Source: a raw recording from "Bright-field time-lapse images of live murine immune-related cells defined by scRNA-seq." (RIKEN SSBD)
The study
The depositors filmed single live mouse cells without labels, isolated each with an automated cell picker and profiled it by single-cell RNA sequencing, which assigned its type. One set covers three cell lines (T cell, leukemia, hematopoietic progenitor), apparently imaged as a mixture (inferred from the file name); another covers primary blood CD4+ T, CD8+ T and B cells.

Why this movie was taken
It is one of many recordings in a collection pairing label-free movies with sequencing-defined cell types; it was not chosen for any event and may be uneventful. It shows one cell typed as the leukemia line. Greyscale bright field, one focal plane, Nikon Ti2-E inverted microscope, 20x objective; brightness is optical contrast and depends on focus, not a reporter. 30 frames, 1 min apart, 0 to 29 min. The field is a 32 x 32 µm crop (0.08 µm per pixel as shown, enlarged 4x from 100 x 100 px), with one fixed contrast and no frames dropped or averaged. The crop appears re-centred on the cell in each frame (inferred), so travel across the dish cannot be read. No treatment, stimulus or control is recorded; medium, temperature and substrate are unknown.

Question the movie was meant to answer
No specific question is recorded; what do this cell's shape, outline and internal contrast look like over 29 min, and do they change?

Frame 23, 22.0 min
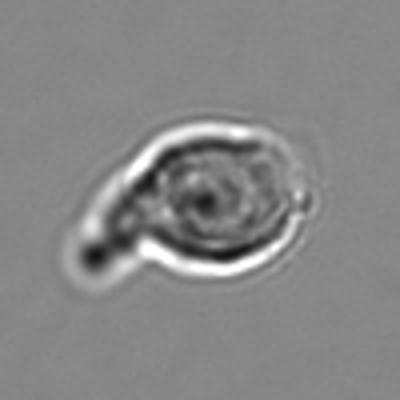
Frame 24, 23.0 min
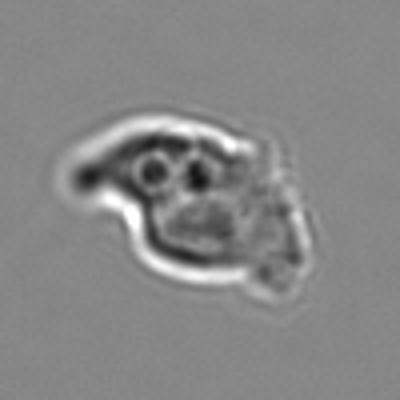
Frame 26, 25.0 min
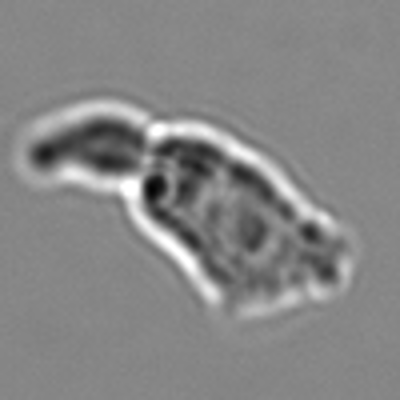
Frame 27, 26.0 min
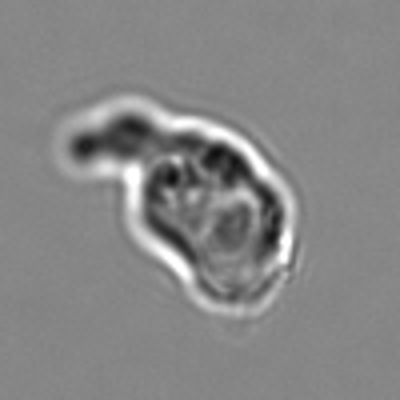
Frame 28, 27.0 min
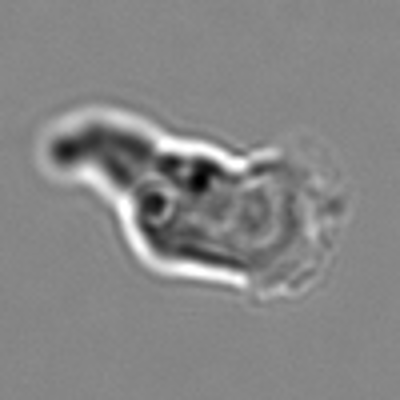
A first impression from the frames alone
The front alternates between smooth and ragged in every consecutive frame for eight frames, at the sampling limit. Seen: the front is smooth or withdrawn at 22, 24, 26 and 28 min and a ragged or thin sheet at 23, 25, 27 and 29 min. From 25 to 28 min length follows (about 27, 20, 24, 20-21 µm), though the thick body does not lengthen at 29 min. Established: excitable or oscillating actin-myosin fronts are known in other amoeboid cells. Inference: the front may have become a near-regular oscillator after the 20-21 min reversal, since earlier ragged and smooth phases are less orderly. At 1 frame/min a 2-min alternation sits at the Nyquist limit, so the true period could be shorter and aliased. The pattern was picked after viewing, so chance alternation is possible.

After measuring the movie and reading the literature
Flickering cell front, but no proven rhythm
One crawling mouse leukemia cell keeps spreading and withdrawing a thin sheet at its front, and although its last eight one-minute snapshots alternate up and down, a run that long turns up about half the time when the same measured values are shuffled.

This polarised mouse leukemia cell carries a dense tail and a restless front that spreads thin, low-contrast sheets, then thickens or withdraws. The first reader saw the front alternate between smooth and ragged over the last eight frames and wondered whether it had become an oscillator. The deciding test, imaging at 2-5 s per frame, cannot be run here.

The ordering is in the pixels, in one run in one cell. Front-half thin-sheet area reads 44, 59, 47, 64, 9, 90, 40 and 57 µm² at 22-29 min, alternating at three thresholds, with front halo alternating inversely. Shuffled crops I scored also alternated, although I had already seen the movie. The states are graded: only 24 min scored clearly smooth. Edge roughness and length do not alternate, and a whole-cell measure lacks the 25-min peak. Background and tail sharpness do not alternate, so focus drift or repeated frames are unlikely, though a tilting front cannot be excluded.

The ordering is weak evidence for rhythm. Half of random 30-point series contain an eight-point zigzag; permuting this cell's own sheet areas gives p = 0.52. The amplitude of alternation is borderline if the window were chosen beforehand (p = 0.02-0.06), but 0.21-0.42 after allowing for its selection. Injected eight-frame oscillations are caught in 91-100% of trials when clean, but in only 22-59% at 30% noise. A clean oscillator is therefore disfavoured and a noisy one remains possible. One threshold keeps a nominal two-minute autocorrelation after detrending (p = 0.02); the other two and the halo do not. The halo also zigzags for nine points at 14-22 min, across the reversal, against an onset afterwards.

Three of three other leukemia cells flicker; the one T-line and one progenitor cell examined have almost no sheets. Zigzags of nine and ten frames occur in two of those leukemia movies, one badly clipped; none of five movies exceeds chance.

The simplest biology is irregular turnover of leukocyte-type lamellar protrusions. In HL-60 cells these live about 60 s and mostly collapse into filopodia-like tangles (PMC5614560). If this cell is similar, which is untested, frames a minute apart are nearly independent draws. Rac/Rho cycles at other cells' fronts are described (PMC7380942), but mechanism was not tested here. The record reports no front dynamics.

Conclusion: the flicker is real and ordinary; the eight-frame order is most likely chance.

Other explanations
1. Real near-2-min oscillator, or a faster one aliased, starting after the 20-21 min reversal: about 10%. For: sheet area at three thresholds, halo and scores alternate; one nominal lag-2 result. Against: scan-corrected p = 0.21-0.42; the 2.0 and 2.1 min bins hold only 5% and 11% of power; length and roughness do not alternate. The halo zigzags for 9 points at 14-22 min, spanning the reversal, which speaks against onset afterwards, though halo is only one measure. Power is low for a noisy oscillator, so it is not excluded.
2. Loosely quasi-periodic front with variable 1-3 min intervals throughout: about 7%. It overlaps with the best explanation and cannot be separated at this frame rate.
3. Focus or frame artefact: about 3%. Tail sharpness, background and frame differences do not alternate. One focal plane cannot exclude the front tilting or lifting in and out of focus. The data were not averaged and no frames dropped; 4x bicubic enlargement and fixed contrast apply equally to all frames and cannot create alternation. Once-a-minute sampling can alias a faster rhythm, and excerpting the last 8 of 30 frames inflates apparent order.

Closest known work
PMC5614560 (opened, passages), the nearest: HL-60 neutrophil-like cells; thin free-standing lamellar pseudopods with about 60 s lifespan, most collapsing into filopodia-like tangles. Same: thin sheets coming and going on the minute scale, ragged collapse forms. Differs: human line, chemoattractant, fast 3D fluorescence; no 2-min rhythm in the passages read. Left as new: only that a similar-looking flicker occurs in a few label-free mouse leukemia-line cells.
PMC7380942 (opened, passages): Rac1/RhoA oscillations driving protrusion-retraction cycles at the front. Same: oscillating front. Differs: model plus biosensors in a mesenchymal-type migrating cell.
PMC10553818 (abstract only): local negative feedback on Rac at the HL-60 leading edge; a possible mechanism, not tested here.
PMC9033267 (abstract only): HL-60 leading-edge fluctuations that emerge and relax; finer scale and high-speed imaging.
PMC9763939 (abstract only): amoeboid migration of human B-leukemic and lymphoma cells under confinement.

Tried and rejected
Whole-cell weak-contrast area without front restriction: leaks into the pale cell interior in several frames and shows no peak at 25 min; replaced by front-half measures at three thresholds, a choice that favours the alternation. Edge roughness and gap fraction: no strict alternation. Focus alternation: not found. plate11_57 as a clean replicate: clipped in 22 of 30 frames. Unnormalised amplitude scan: p = 0.26-0.73, but poor power. Tail positions in the main movie were placed by hand and one fixed tail point was used for plate2_3, so the front-half cut is approximate. Not possible here: faster imaging, inhibitors, scoring by someone who had not seen the movie.

